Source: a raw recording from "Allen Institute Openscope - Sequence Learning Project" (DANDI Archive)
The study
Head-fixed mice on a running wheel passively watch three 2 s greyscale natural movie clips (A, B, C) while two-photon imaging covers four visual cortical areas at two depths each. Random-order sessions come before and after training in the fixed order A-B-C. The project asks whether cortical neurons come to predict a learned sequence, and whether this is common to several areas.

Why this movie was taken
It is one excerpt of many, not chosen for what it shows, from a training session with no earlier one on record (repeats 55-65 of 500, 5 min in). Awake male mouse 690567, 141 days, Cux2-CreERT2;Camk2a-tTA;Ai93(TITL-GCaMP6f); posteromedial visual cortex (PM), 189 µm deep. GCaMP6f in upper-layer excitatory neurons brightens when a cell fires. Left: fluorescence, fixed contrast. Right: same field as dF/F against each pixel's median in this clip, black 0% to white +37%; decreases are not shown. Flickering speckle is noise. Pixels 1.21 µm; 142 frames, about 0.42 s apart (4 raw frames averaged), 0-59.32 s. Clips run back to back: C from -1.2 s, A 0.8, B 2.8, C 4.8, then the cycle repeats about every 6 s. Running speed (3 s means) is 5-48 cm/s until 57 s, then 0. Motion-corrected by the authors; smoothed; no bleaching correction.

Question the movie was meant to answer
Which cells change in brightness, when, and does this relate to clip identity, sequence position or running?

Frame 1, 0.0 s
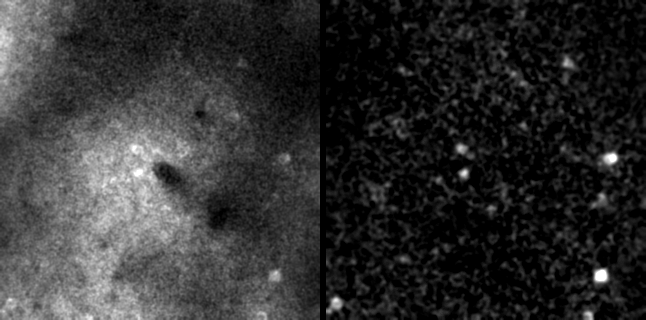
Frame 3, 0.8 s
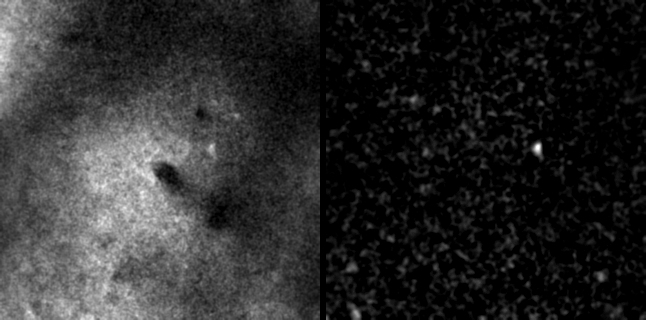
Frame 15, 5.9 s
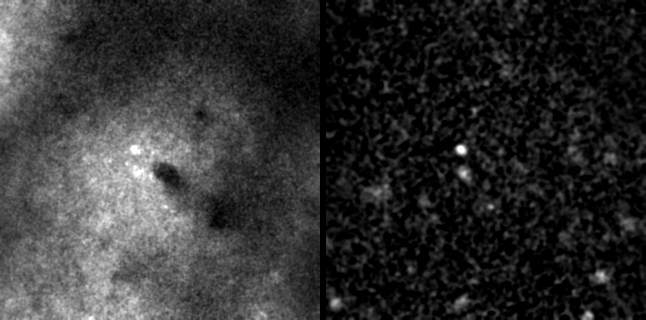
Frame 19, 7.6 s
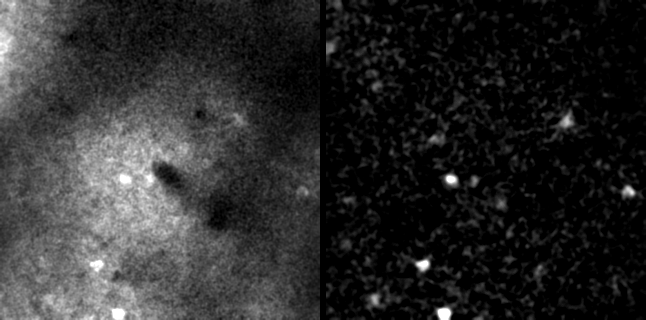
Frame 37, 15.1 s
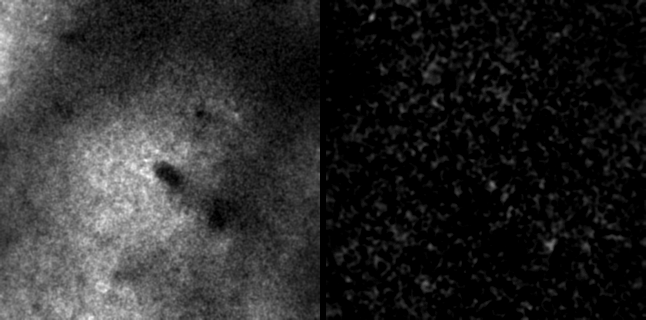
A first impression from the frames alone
The reliable mid-C neuron appears to strengthen over repeats while its neighbour drops out. Seen: the two neighbours fire together at 0.0 and 5.9 s. The reliable member is moderate at 0.0 s, weaker than its neighbour at 5.9 s and weak at 11.8 s. At closely matched clip phase it later reaches the display ceiling, at 24.0 and 48.0 s (against 0.0 s) and at 53.9 s (against 5.9 s). The other neighbour is not seen at these later C passes. Inference: the C response may be concentrating onto one cell within about ten repeats, by potentiation, loss of a competitor or changed inhibition. This is early in a session with no earlier training on record, so rapid stimulus-specific plasticity is conceivable. A slow axial drift that brings one soma into focus and moves the other out would look the same, and phase sampling at 0.42 s is coarse.

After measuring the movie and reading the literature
One neuron steps up, neighbour drops; no learning shown
One mouse visual neuron fired at the same movie moment in ten of ten passes, more strongly from the fourth on, while a neighbour fired strongly only in the first two; this single step, in 1 of 12 reliable cells, is not evidence of learning, and its cause is untested.

Missing first: the full 500 repeats, unclipped values, a z-stack and pupil are not available, so no cause could be tested.

What is seen. A neuron beside the central vessel in PM answers clip C in 10 of 10 passes. Its peaks are about 18 % in passes 1-3 and 21-24.5 % in passes 4-10, also at matched clip phase. Late frames are clipped; a fit to unclipped pixels widens the difference to 1.8-fold, by extrapolation. Its neighbour fires strongly in 2 of 10 passes, the first two, and at most weakly later. The reader's 'weak' response at 11.8 s is no weaker than that at 0.0 s.

What it is not. Strengthening with repetition should continue; this steps once and shows no rise in passes 4-10 (rho -0.43, -0.11, 0.04 by three measures). The neighbour stops one pass before the rise. These are repeats 55-65, not first exposures.

How unusual is it? My first comparison missed the very cell in question, so I reran it with one that finds it. One of 12 reliable cells here shows a step at p<0.05, this one, and about 0.6 is expected by chance; none of 15 in three other movies has its first three passes lowest. Corrected for 12 cells, its p of 0.017-0.040 becomes about 0.2-0.5. In the same mouse's later movie 3 of 10 cells step, all downward, so steps happen; running also stopped in that movie, so state may be involved (inferred).

At the registered position three days later a C-timed spot nearly fails in 2 of 10 passes and recovers. Identity is inferred, because depth differs.

Against my reading: this cell is the least variable of the 12, its uncorrected tests pass 0.05, the fit trend is p 0.048, and the two cells tend to oppose (rho -0.60, p 0.067). Resting brightness of the neighbour slips slightly and the reliable cell's centroid shifts by about 1.5 px, so a small axial shift is not excluded, although registration and static structure are stable. I therefore lower ordinary variability to about 70 %.

Could processing make it? Averaging to 0.42 s alters single peaks, not the phase-matched difference; clipping hides a rise; a ten-pass excerpt can make a passing fluctuation look lasting, and this cannot be excluded.

The nearest opened paper, PMC8397750, already describes precisely timed, variable-rate movie responses in V1. What is left is one pair of cells in PM, which shows no learning.

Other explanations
1) A state change, arousal or pupil: about 12 %. For: in the other training movie of this mouse 3 of 10 reliable cells step (p<0.05), all downward, and running stops about 24 s in, so steps without any plasticity claim do occur; that link is inferred. Against: here running continues, with integral against speed rho -0.48, p 0.19 and peak -0.19, p 0.60. Pupil not available.
2) Rapid plasticity or competition: about 7 %. For: order of the passes, opposite changes in N and R. Against: one step, no further rise, N stops at pass 3 but R rises at pass 4, one pair only, and these are repeats 55-65.
3) Axial or lateral drift: about 6 %. Against: shifts within 0.2 px, block correlations flat (0.971 to 0.966), resting soma/surround nearly constant for R (1.018-1.030). For: N's ratio slips from 1.038 to 1.025, and R's centroid moves about 1.5 px after pass 3, though it goes back in pass 7 and clipping may bias it. No z-stack.
4) Sampling, averaging, clipping: about 5 %. Averaging 4 frames to 0.42 s can change any one peak; phase matching leaves the difference. Clipping hides rather than makes a rise.

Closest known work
Nearest opened: PMC8397750 (passages). V1 L2/3 responses to repeated natural movies are temporally precise but stochastic spiking episodes, with rates varying between trials and more between weeks. Same: fixed moment, variable amplitude. Differs: V1, GCaMP6s, weeks, no A-B-C order. Left as new: only that the example is in PM and steps once, which is not a finding.
PMC8397766 (passages): natural-movie drift over weeks; notes substantial trial-to-trial variability.
PMC9481246 (passages): movie-repeat similarity depends on behavioural state; Neuropixels units.
PMC11906431 (passages): flash-evoked potentials grow within seconds to minutes in V1; not single cells, not movies.
PMC10849505 (abstract) and PMC6971207 (abstract): learning or stimulus-selective plasticity over days.

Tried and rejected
Withdrawn: a check's reliable-cell comparison (missed R, 4/3/0/2 cells), replaced by a check. Its population similarity by lag is kept only as weak context: no fall in the main movie (0.25 at lag 1, 0.37 at lag 7), but a fall in two others. Early-minus-late template correlation discarded (frames in own template). Running: not significant. In a check the duplicate other6 ROI is counted once, and phases in that movie are relative, not true clip phase. Clip preference near R in the random-order movie: C +2.8 %, others -0.3 to -1.2 % (noise 2.2 %), C against the rest p 0.00009 at one of three positions tried, effect falling to nothing 7 px away; suggestive of stimulus driving, cell identity inferred.

